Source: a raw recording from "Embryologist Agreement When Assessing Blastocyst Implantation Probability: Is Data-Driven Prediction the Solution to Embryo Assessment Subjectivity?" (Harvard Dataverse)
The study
It concerns how far embryologists agree when they judge an embryo's chance of implanting, and whether data-driven prediction could help with subjectivity. The deposit's spreadsheets show that embryologists and a model graded the videos and that three embryologists gave Gardner scores. This embryo's grade and outcome are not given here.

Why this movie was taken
It is one of many routine recordings collected for grading, not chosen for any event. It shows one living human IVF embryo in a round microwell of a time-lapse incubator (EmbryoScope-type, inferred). Grey is label-free transmitted light at one focal plane; no fluorescent marker. The large ring is the well wall. There are 458 frames, about 15 min apart, from 0.8 h to 115.0 h on the instrument's clock (zero not stated; inferred: insemination). Frame 100 = 25.5 h, 200 = 50.6 h, 300 = 75.5 h, 400 = 100.5 h. No treatment or stimulus is recorded; insemination method, culture conditions and pixel size are unknown. Frames were resampled to even steps, so a few repeat; a later part with no embryo in view was cut. Corner labels are blanked, frames shrunk, no registration. Abrupt whole-field shifts in position, focus or brightness are probably instrumental.

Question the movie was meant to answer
What visible changes, if any, does this embryo undergo during the recording, and when?

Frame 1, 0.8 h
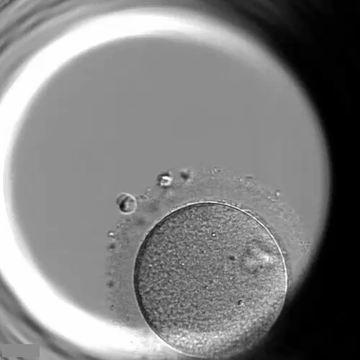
The system is a single human egg at the start of development. One large cell carries the stored RNA, proteins and mitochondria that will run the first divisions, and the zona pellucida, a glycoprotein coat, encloses it. In human embryos generally, sperm-triggered calcium oscillations release the egg from metaphase II, a second polar body is extruded within a few hours, two pronuclei form and fade within about a day, and cleavage follows. Embryonic transcription takes over around the four- to eight-cell stage, before compaction and blastocyst formation around days 4 to 5. The recording asks which of these steps this embryo completes, and when.

At 0.8 h the egg is one undivided, round cell with evenly granular cytoplasm and no visible pronuclei, as expected this early. It nearly fills the zona, so the perivitelline space is very narrow. The zona appears as a broad, translucent halo, with a few rounded bodies at its outer edge, probably leftover cumulus cells or fragments. Stripping this early suggests ICSI, but the frame cannot prove it. A smooth, bright patch near one side of the egg could be a polar body lying out of focus or locally disturbed cytoplasm; one focal plane cannot decide. Fertilization is not yet demonstrated.

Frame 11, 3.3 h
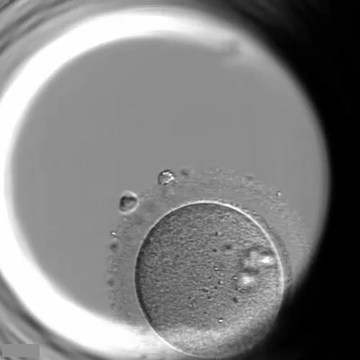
The egg is probably completing meiosis II and casting off its second polar body, the first visible sign that it has been activated. A second smooth, bright body appears faintly beside the original patch at about 1.5 h, sharpens by 2.0 to 2.5 h and then persists. This supports reading the original patch as the first polar body, seen out of focus over or under the egg, with the new one beside it because the meiotic spindle sits in the nearby cortex. The timing fits human eggs generally, but vacuoles or a fragmenting first polar body remain possible, since no pinching-off is visible in this plane.

The egg also contracts as this happens. Its diameter falls by about 6% between 0.8 and 2.8 h, roughly a sixth of its volume if it stays spherical, then holds steady, and the perivitelline space opens most clearly on the polar-body side. Cortical granule release and fluid loss after activation could contribute. Small inclusions become more apparent in that half of the cytoplasm, perhaps through movement or a focus change. No pronuclei are visible yet, so fertilization remains unproven.

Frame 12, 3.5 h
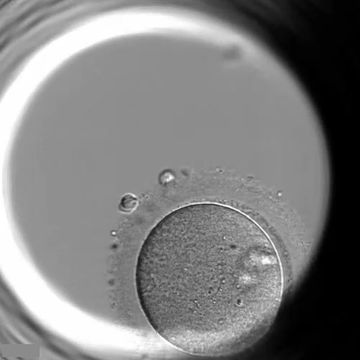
The egg shows no clear developmental step over these 15 minutes. It is still one round cell with no pronuclei and no cleavage furrow, consistent with an egg finishing meiosis II or just past it. In human eggs generally, pronuclei become visible some hours later, once the chromatin of each parent has decondensed and acquired a nuclear envelope.

The two presumed polar bodies stay side by side. The newer one looks fainter and less sharply bounded, but the cells or fragments on the outer zona and the well wall change sharpness at the same time, so a small focal shift explains this better than resorption. The same shift brings a different set of small inclusions into view, so their apparent rearrangement is not good evidence of cytoplasmic streaming. It also weakens the earlier suggestion that inclusions moved toward that side. The perivitelline space remains narrow, with no further clear contraction.

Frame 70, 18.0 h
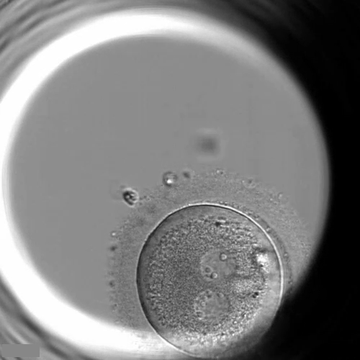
The egg has become a two-pronuclear zygote, which makes normal fertilization very likely and resolves the doubt in my earlier notes. Two pronuclei appear faintly together near the centre by 6.0 h, are clearly bounded by 8.3 h, and enlarge until about 13 h as they import protein and their chromatin decondenses. Which is maternal cannot be read here. They lie side by side and shift modestly toward the polar-body side by about 13 h, probably moved by microtubules and dynein.

Nucleolar precursor bodies become larger and more distinct inside them: a few sit in one pronucleus, while more, smaller ones line part of the other's rim, so the pair is not matched. Meanwhile organelles withdraw from the cortex, leaving a clear halo that is obvious by 10.8 h and broader later; in human zygotes generally, mitochondria gather centrally. DNA replication is probably under way or complete by 18.0 h, but both pronuclei remain intact and no furrow has formed.

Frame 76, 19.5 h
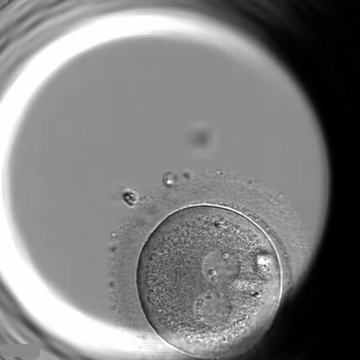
The zygote remains at the two-pronuclear stage, with its parental genomes still in separate, intact envelopes. It is probably in late S phase or G2, before the rise in CDK1 activity that dismantles the envelopes at mitotic entry. Both pronuclei stay side by side and drift only slightly toward the polar-body side, without merging. That is normal: in human zygotes generally, the envelopes break down first and the chromosomes meet on the first mitotic spindle.

Inside the pronucleus nearer the polar bodies, the paired nucleolar precursor bodies change their relative positions, and one becomes faint by 19.5 h while the single body opposite remains clear. Pronuclear rotation or movement through the focal plane explains this as well as fusion or dissolution. The other pronucleus still carries several small precursors along part of its rim, though less distinctly. The organelle-poor cortex persists, and no cleavage furrow has formed.

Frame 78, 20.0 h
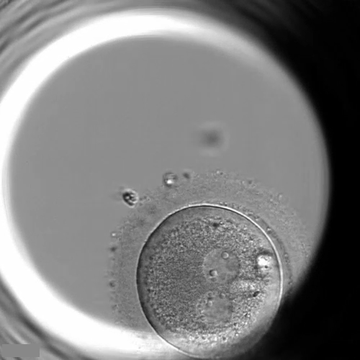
The zygote holds at the two-pronuclear stage, with both pronuclear envelopes still intact at 20.0 h. It has probably not yet reached the CDK1 activity needed to dismantle them, though a label-free view cannot separate late S phase from G2. Both pronuclei keep clear, rounded profiles and remain side by side near the polar-body side, and the organelle-poor cortex persists without a furrow.

Nucleolar precursor bodies stay visible in both. In the pronucleus nearer the polar bodies, two remain distinct at opposite sides, while the faint partner seen at 19.5 h is no longer clear. In the other, a few small bodies still sit near its rim, but they and part of the boundary look less sharp. Focus changed at 19.8 h and largely returned by 20.0 h, so small rotations or movements through the plane are likelier than precursor fusion or the start of envelope breakdown.

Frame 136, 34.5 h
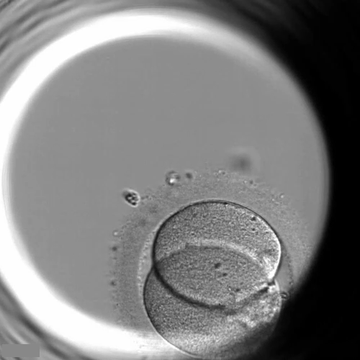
The zygote has completed its first mitosis and become a two-cell embryo. The organelle-poor cortex goes first: granular cytoplasm has spread back to the cell edge by about 22.0 h, while both pronuclei are still visible. The pronuclei are only faint outlines at 22.3 h and have vanished by 22.5 h, so their envelopes probably broke down as CDK1 activity rose. In other human zygotes, central granules also move back to the cortex after the halo stage (PMC8620661); cytoskeletal reorganization near mitotic entry is the likely cause. The cell is still single, though its outline is changing, at 24.5 h, and two blastomeres are present at 24.8 h. Cleavage therefore comes about 2.0 to 2.3 h after pronuclear loss, with the actomyosin furrow itself falling between images.

The sisters look similar in size, although one lies partly over the other and the lens-shaped area is their overlap, not a third cell. Their margins stay uneven, with small scalloped bulges from about 25 to 26.5 h and a deep notch around 27.3 h, then round up as the pair gradually turns or slides within the zona, reducing the overlap and opening perivitelline space. Granular material that becomes visible by the cleft from about 30 h may be polar bodies or small fragments. No nuclei are clearly resolved, and neither blastomere has divided by 34.5 h, consistent with a long second cell cycle.

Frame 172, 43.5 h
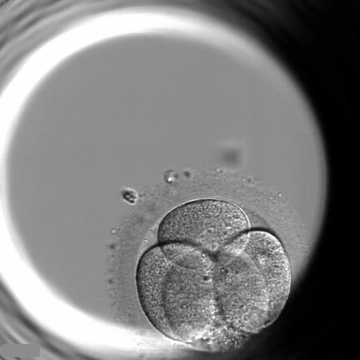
Both blastomeres have gone through the second round of mitosis, one shortly after the other, and the embryo is at the four-cell stage. The upper cell divides first: a furrow cuts in from the zona side at 35.3 h and its two daughters are separate at 35.5 h. The lower cell follows by about 35.8 h, making four cells by 36.0 h. The second cell cycle therefore lasted about 10.5 to 11 h, and the two divisions were only about 15 to 30 minutes apart. The daughters slide past each other over the next hour or two until three blastomeres in focus overlie one deeper cell. This suggests a tetrahedral packing, which arises when the two division planes are roughly perpendicular.

Granular bodies, probably cytoplasmic fragments, fill the cleft between the lower cells at 37.5 h. That gap then narrows as the cells broaden against each other, leaving the visible granules mostly at its outer end; they may be displaced or hidden rather than resorbed. Cell outlines remain distinct, so this is settling after division, not compaction. No further division occurs by 43.5 h, consistent with a long third-cycle interphase.

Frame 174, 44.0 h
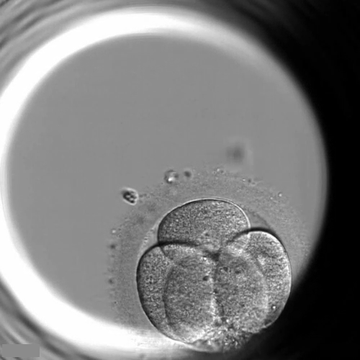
The embryo remains at the four-cell stage, with no new furrow or extra cell, so its blastomeres are still in the third cell cycle. Nothing in their shape or packing clearly changes over these 30 minutes. The deep fourth blastomere keeps the same broad oval, seen through the two lower cells, that it had over the previous hour, which supports the four-cell reading.

The small lens-shaped contour where the deep and upper cells overlap is sharp at 43.5 h and faint at 44.0 h, but it was also faint just before 43.5 h, and focus moves at 43.8 h. It is therefore best read as an overlap line moving in and out of the plane, not as a nucleus losing its envelope or a cell rounding for mitosis. The outer cell outlines and cleft granules are essentially unchanged, and there is no compaction. This quiet interval fits blastomeres growing through interphase or replicating their DNA, although the label-free view cannot show which.

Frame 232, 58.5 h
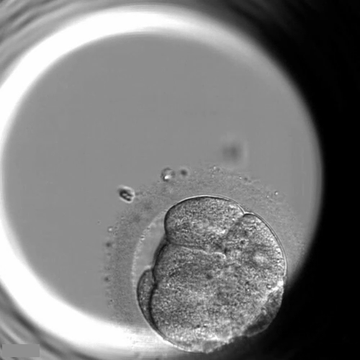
The embryo has passed through its third round of cleavage and then begun to draw its blastomeres together. Four cells persist to about 48.5 h. One lower cell starts to change outline at 48.8 h and is cut across by a furrow at 49.0 h, making five cells. Another lower division follows by 49.5 h, giving probably six or more, and further contours appear beneath the large upper cell from about 50.5 h. By 51.3 h there are probably six to eight blastomeres, so the divisions are staggered over roughly 2.5 h. Overlap still hides the exact number.

From 53.8 to 58.5 h the outer notches become shallower and inner boundaries fade as the cells broaden against one another. E-cadherin adhesion and cortical actomyosin, which drive compaction in human embryos generally, may be starting this, but it would be early, and overlap also blurs borders. The upper cells remain distinct, so compaction is incomplete at most. Perivitelline space opens on one side, where a thin, lens-shaped profile lies between the main mass and the zona. It emerges where the edge of a cell had been squeezed out, so it is probably the rim of a flattened blastomere rather than a separate fragment. Granular material persists at the opposite edge.

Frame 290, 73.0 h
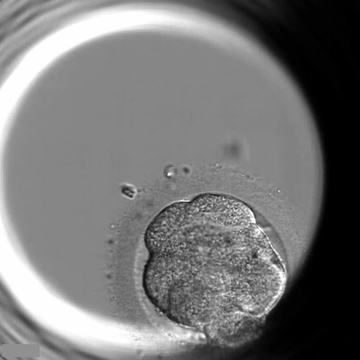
The embryo goes through a fourth round of cleavage, loosening its early cell contacts to divide and then re-establishing them. Blastomeres flatten further until 63.3 h and inner borders nearly vanish. A notch opens in the lower margin from 63.8 h, and by 64.8 h cells in the lower half have rounded up and more, smaller ones are visible. By 65.8 h rounded, clearly separate cells surround the mass, including a full, rounded cell where the thin profile had lain against the zona. The large upper cell divides last, with new contours beneath it at 66.5 h and separate daughters by 67.0 h, so the divisions are asynchronous and spread over about two hours. The embryo probably now has more than eight cells, though overlap prevents an exact count. Mitotic rounding, with stiffer cortices and weaker adhesion, probably explains the loosening.

By 70.5 h the cells are spreading against one another again, and by 73.0 h most inner borders are indistinct, although outer notches remain. E-cadherin contacts and actomyosin tension probably drive this renewed compaction, still partial. A rounded, granular body about the size of a blastomere, or a cluster of fragments, stays outside the main mass at the lower edge.

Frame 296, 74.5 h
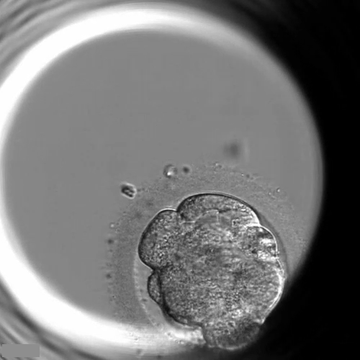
The embryo's renewed compaction does not hold: its outer blastomeres partly round up and loosen again, as they did around 65.8 h. From about 73.8 h the notch between the two upper cells deepens and the left one bulges outward, while curved cell borders reappear beneath the upper cell by 74.0 to 74.5 h. On the opposite flank, a blastomere gradually swells into the perivitelline space; bright, banded texture there is probably light refracted by folded membranes or small fragments. The bodies on the zona stay equally sharp, so focus does not explain this.

Cortical stiffening and weakened adhesion as some cells approach or enter mitosis could drive the loosening, but no furrow is resolved, and fluctuating contractility or cell rearrangement is also possible. The small lobe exposed below the left cell from 74.0 h is probably the edge of a deeper cell uncovered as its neighbour retracts, though a new daughter or a fragment cannot be excluded. The granular mass at the lower edge remains excluded.

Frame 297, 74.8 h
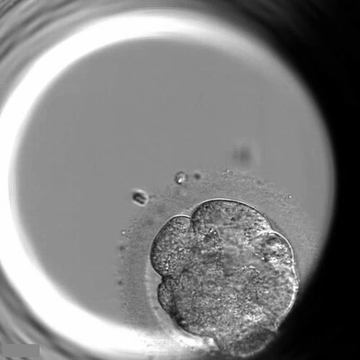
The embryo keeps loosening, and the flank blastomere shows it best. Relative to its neighbours and the zona, this cell bulges further outward, its exposed edge becomes a smoother, fuller arc, and it takes up much of the narrow perivitelline gap beside it. The notch between the two upper cells also deepens slightly. Higher cortical actomyosin tension or weaker adhesion to neighbours would produce this rounding. Approaching mitosis is one possible cause, but there is no furrow or new daughter cell, and fluctuating contractility fits as well.

The bright bands in the flank cell give way to a coarser, mottled texture, and the curved border beneath the upper cell becomes less distinct while a granular patch appears nearby. The whole well shifts and focus changes slightly, so these internal changes cannot be assigned confidently to organelle or cell movement. The small lobe below the left cell persists, and the granular mass remains outside the main group.

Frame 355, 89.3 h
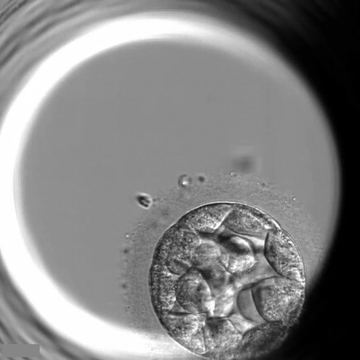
The embryo has moved from unstable compaction to cavitation, becoming an early blastocyst. The loosening peaks around 77.3 h, when the upper cell is strongly domed; contacts then broaden through 82.0 h. Divisions follow: a rounded cell at the upper margin at 83.5 h is replaced by two or three smaller ones by 83.8 h. By 84.5 h more, smaller cells are visible and flattened outer cells wrap the inner mass.

Clear clefts separate cells on one side by 86.8 h and by 89.3 h form broad, branching gaps through much of the interior. In mammalian embryos generally, Na⁺/K⁺-ATPase drives ion transport, water follows, and tight junctions retain the fluid; pressure can open many small pockets that then merge. The scattered gaps suit that mechanism, though the movie cannot show transport.

Outer cells, probably early trophectoderm, now form a smooth rim against the zona, closing the perivitelline space without clearly thinning the zona. Cells still bridge the cavity, so no inner cell mass is yet definable. The body that stuck out at the lower edge has become flush with the outline by about 76 h, bulges again around 84 to 87 h, and lies within the rim by 89.3 h. It was therefore probably a loosely attached blastomere; the well wall shades this edge, so its darkness is not a property of the cell, and a few fragments may lie beside it.

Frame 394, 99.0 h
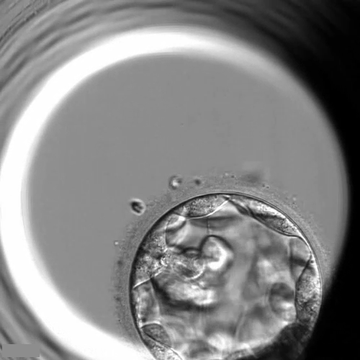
The embryo has become an expanding blastocyst, with its small fluid pockets merging into one dominant cavity. Expansion is not steady. At 92.5 h the embryo shrinks slightly, its gaps narrow, and one flank pulls back to expose rounded bodies between it and the zona, probably excluded fragments. This looks like a brief partial collapse from a leak or contraction. It recovers by about 94.3 to 95.0 h, and diameter ends about 20% above its 89.3 h value, with the fastest visible growth after 95.8 h.

Fluid pressure probably stretches the outer cells, now thin, lens-shaped trophectoderm, and the zona clearly thins too, losing about a third of its visible width. Resealed tight junctions would let pressure build.

An inner group stays attached to one side, probably the forming inner cell mass, though still loose. One of its cells is strikingly round at 97.3 h, perhaps mitotic or poorly adherent; a distorted lobe occupies that place at 99.0 h, with no division resolved. A fine thread is faintly visible from about 98 h between this cell and the nearby trophectoderm, and is clear at 99.0 h; it may be a membrane bridge drawn out as the cavity widens.

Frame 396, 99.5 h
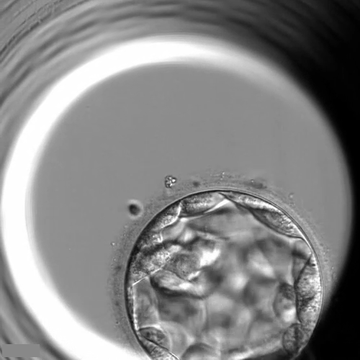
The blastocyst keeps expanding while its inner cells settle into a flatter group, consistent with fluid entering the cavity faster than it leaks out. Its diameter grows by roughly 2 to 3%. The trophectoderm stays pressed against the zona as thin, lens-shaped cells with no retraction, so there is no new collapse.

The rounded lobe projecting from the inner group flattens by 99.3 h and is gone from view by 99.5 h, leaving angular cells closer to the wall. Adhesion or changing cortical tension could draw it in, but the cells outside the zona change focus unequally and the blurred pattern across the cavity changes at the same step, so tilt or rotation probably contributes. No division is resolved. The fine thread that joined the lobe to the nearby trophectoderm, possibly a cytoplasmic string, is shorter at 99.3 h and absent by 99.5 h; breakage, retraction or loss of focus could explain this.

Blurred patches across the cavity are probably trophectoderm above or below the plane. Cells at the lower edge emerge from the well-wall shadow as the embryo shifts.

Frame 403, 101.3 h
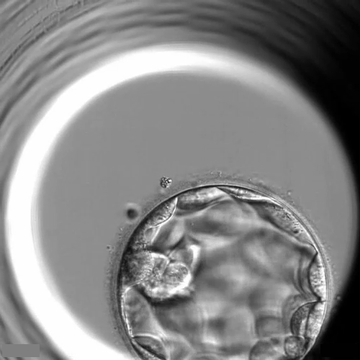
The blastocyst keeps inflating while its inner cells gather into a more compact inner cell mass. Its diameter grows by about 6 to 7%, roughly a fifth in volume if it stays near-spherical. The trophectoderm stretches thinner, most clearly on the flank opposite the inner group, and the zona narrows further, all without collapse. Continued ion-driven water entry against a sealed epithelium would explain this.

The angular, spread inner cells draw together from about 100.3 h and by 101.3 h form a rounded, wall-attached cluster with one distinct round cell at its cavity face. Cell–cell adhesion and cortical tension probably drive this, though rotation or tilt may add to it. The flattening at 99.5 h was therefore temporary or partly a matter of viewing angle.

On the opposite flank, a domed pair with a straight shared border appears by 100.3 h and persists. It could be newly divided trophectoderm, but no furrow is seen, and overlapping cells moving into the plane fit too.

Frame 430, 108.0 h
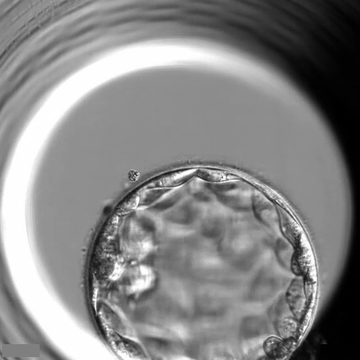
The blastocyst enlarges its cavity further and stretches its trophectoderm and zona, but not steadily. Its diameter dips by 2 to 3% at 101.5 to 102.0 h, regains its earlier size by about 103.0 h, slips back by a similar amount at 104.3 to 106.0 h, then grows fast, ending roughly 9% wider. The dips probably reflect small leaks or contractions that briefly outweighed ion-driven water entry. The zona thins without hatching.

The trophectoderm shows more, shorter cell profiles along the rim by 104.8 h, and a mosaic of blurred cells across the cavity. Proliferation is likely, but much of this change comes abruptly at 103.5 to 103.8 h, so the embryo probably also turned; no division is resolved.

The inner cell mass loses its distinct round cell by 103.5 h, becomes a smoother block, and appears as two lobes by 108.0 h. Closer packing could hide its borders, but it is increasingly out of focus, so true separation is uncertain. Granular cells against the zona are probably overlying polar trophectoderm.

A beaded thread comes into view from about 101.8 h. By 102.8 h it stretches from near the inner cell mass to a small round body at the opposite flank. After 103.8 h only a short, beaded stub remains on that body, and it shortens by 105.0 h, so the thread probably broke or retracted, although the turn may hide part of it. In other human blastocysts, cytoplasmic strings join these same two cell groups and carry vesicle-like bulges (PMC10366360).

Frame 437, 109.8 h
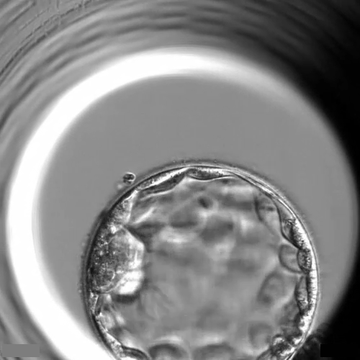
The blastocyst stays expanded, and its inner cell mass now proves to be one compact, wall-attached group rather than two separating lobes, which corrects my doubt at 108.0 h. Its borders shift through 109.3 h, then by 109.5 h it appears as a faceted, granular block with a bright lobe still on its lower side, and it holds that form at 109.8 h. The bodies outside the zona change appearance at the same step, so tilt, rotation or a focal change probably explains most of this sudden sharpening. Adhesion and cortical tension may keep the cells packed, but new compaction is not demonstrated.

Growth is small, about 2% in visible width, suggesting that fluid entry only slightly exceeds leakage and zona resistance. The trophectoderm remains pressed to the thin zona, with no collapse or hatching. Rounded profiles become clearer on the opposite flank and lower edge, probably cells entering the plane. Fine lines fan from beneath the inner cell mass; they could be cell extensions or trophectoderm folds.

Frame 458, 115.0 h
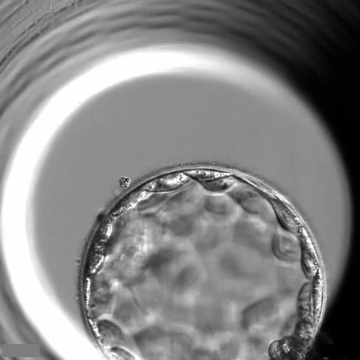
The blastocyst keeps expanding to the end of the recording, widening by about 4%, so fluid entry still probably outpaces leakage. The trophectoderm stays thin against a narrow zona, with no collapse or visible hatching, although the lowest part lies outside the field.

The inner cell mass changes most. It stays a wall-attached block through 113.3 h, with shifting internal borders, then loses its sharp cavity face and becomes a diffuse patch by 115.0 h. Trophectoderm profiles stay crisp along the same wall, and a mosaic of polygonal cells becomes clearer across the cavity. The embryo has therefore probably rolled within the zona, carrying the mass out of the focal plane, since the body outside the zona remains sharp. Flattening or loosening of the mass could contribute, but its disappearance is not evidence of cell loss.

A small refractile body lies against the inner face of the upper trophectoderm at 110.0 to 111.3 h, changes place between images and then leaves view. It is far smaller than its neighbours, so it is probably a fragment or dying cell loose in the cavity. Rounded cells persist at the lower flank; they could be bulging trophectoderm or poorly incorporated cells. The recording ends with an expanded, unhatched blastocyst.

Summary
A fertilized human egg uses stored supplies to cleave, then builds an epithelium that inflates a fluid cavity. A probable second polar body appeared by 2.0–2.5 h while the egg shrank by about 6% in diameter. Two pronuclei were visible from 6.0 h, faded at 22.3 h and were gone by 22.5 h, just after the clear cortex refilled. The zygote was two cells by 24.8 h. The two blastomeres divided at 35.3–35.5 h and about 35.8 h, giving four cells by 36.0 h. A staggered third round began at 49.0 h, giving probably six to eight cells by 51.3 h.

The blastomeres flattened together until 63.3 h, then rounded up as a fourth round of divisions ran to about 67.0 h. Contacts re-formed by 73.0 h, loosened to a peak near 77.3 h, and broadened again through 82.0 h. Adhesion and cortical tension probably govern these swings.

Fluid spaces opened at 86.8–89.3 h and merged into one dominant cavity by 99.0 h, after a brief shrinkage at 92.5 h. Ion-driven water entry probably stretched the trophectoderm and thinned the zona, with small dips at 101.5–102.0 h and 104.3–106.0 h. An inner cell mass formed against one wall, and the embryo ended at 115.0 h expanded and unhatched in view.

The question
The movie answers this clearly for the main stages and partly for the details. The embryo goes from a single egg (0.8 h) to a two-pronuclear zygote (clear at 8.3–22.0 h), two cells (24.8 h), four (36.0 h), probably six to eight (51.3 h), an unstably compacting morula (53.8–82.0 h), an early blastocyst (89.3 h) and an expanded blastocyst (99.0–115.0 h). Pronuclear loss and first cleavage are each placed to within about 15 to 30 minutes.

Overlap in one focal plane hides exact cell counts, and much of the division order, after the four-cell stage. The final state of the inner cell mass is unclear because it left focus by 115.0 h. Hatching was not seen, and implantation potential cannot be read here.

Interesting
First, the embryo compacted and loosened repeatedly (53.8–82.0 h). The loosening at 63.8–67.0 h coincided with new divisions, suggesting that mitotic rounding interrupts adhesion. I am confident of the shape change, less of its cause. Multi-plane imaging of donated research embryos with chromatin, E-cadherin and myosin reporters would test it.

Second, fine threads appeared in the cavity at about 98–99 h and at 101.8–103.8 h. The second was beaded and ended as a short stub on a small body at the flank, as if it broke or retracted. They may be cytoplasmic strings linking inner cell mass and trophectoderm, for signalling or as remnants of stretched contacts; other human blastocysts show such strings with vesicle-like bulges (PMC10366360). Confidence is moderate, because the embryo also turned. Membrane labelling with fast three-dimensional imaging would show their ends and lifetimes.

Third, the zona kept its width until about 89 h, then thinned to roughly a third by 115.0 h. That is more thinning than stretching at constant zona volume predicts, so compression or enzymatic softening may contribute. Confidence is low, since its edge is blurred and part lies outside the field. Calibrated thickness measurements, artificial inflation and protease inhibitors could separate these causes.

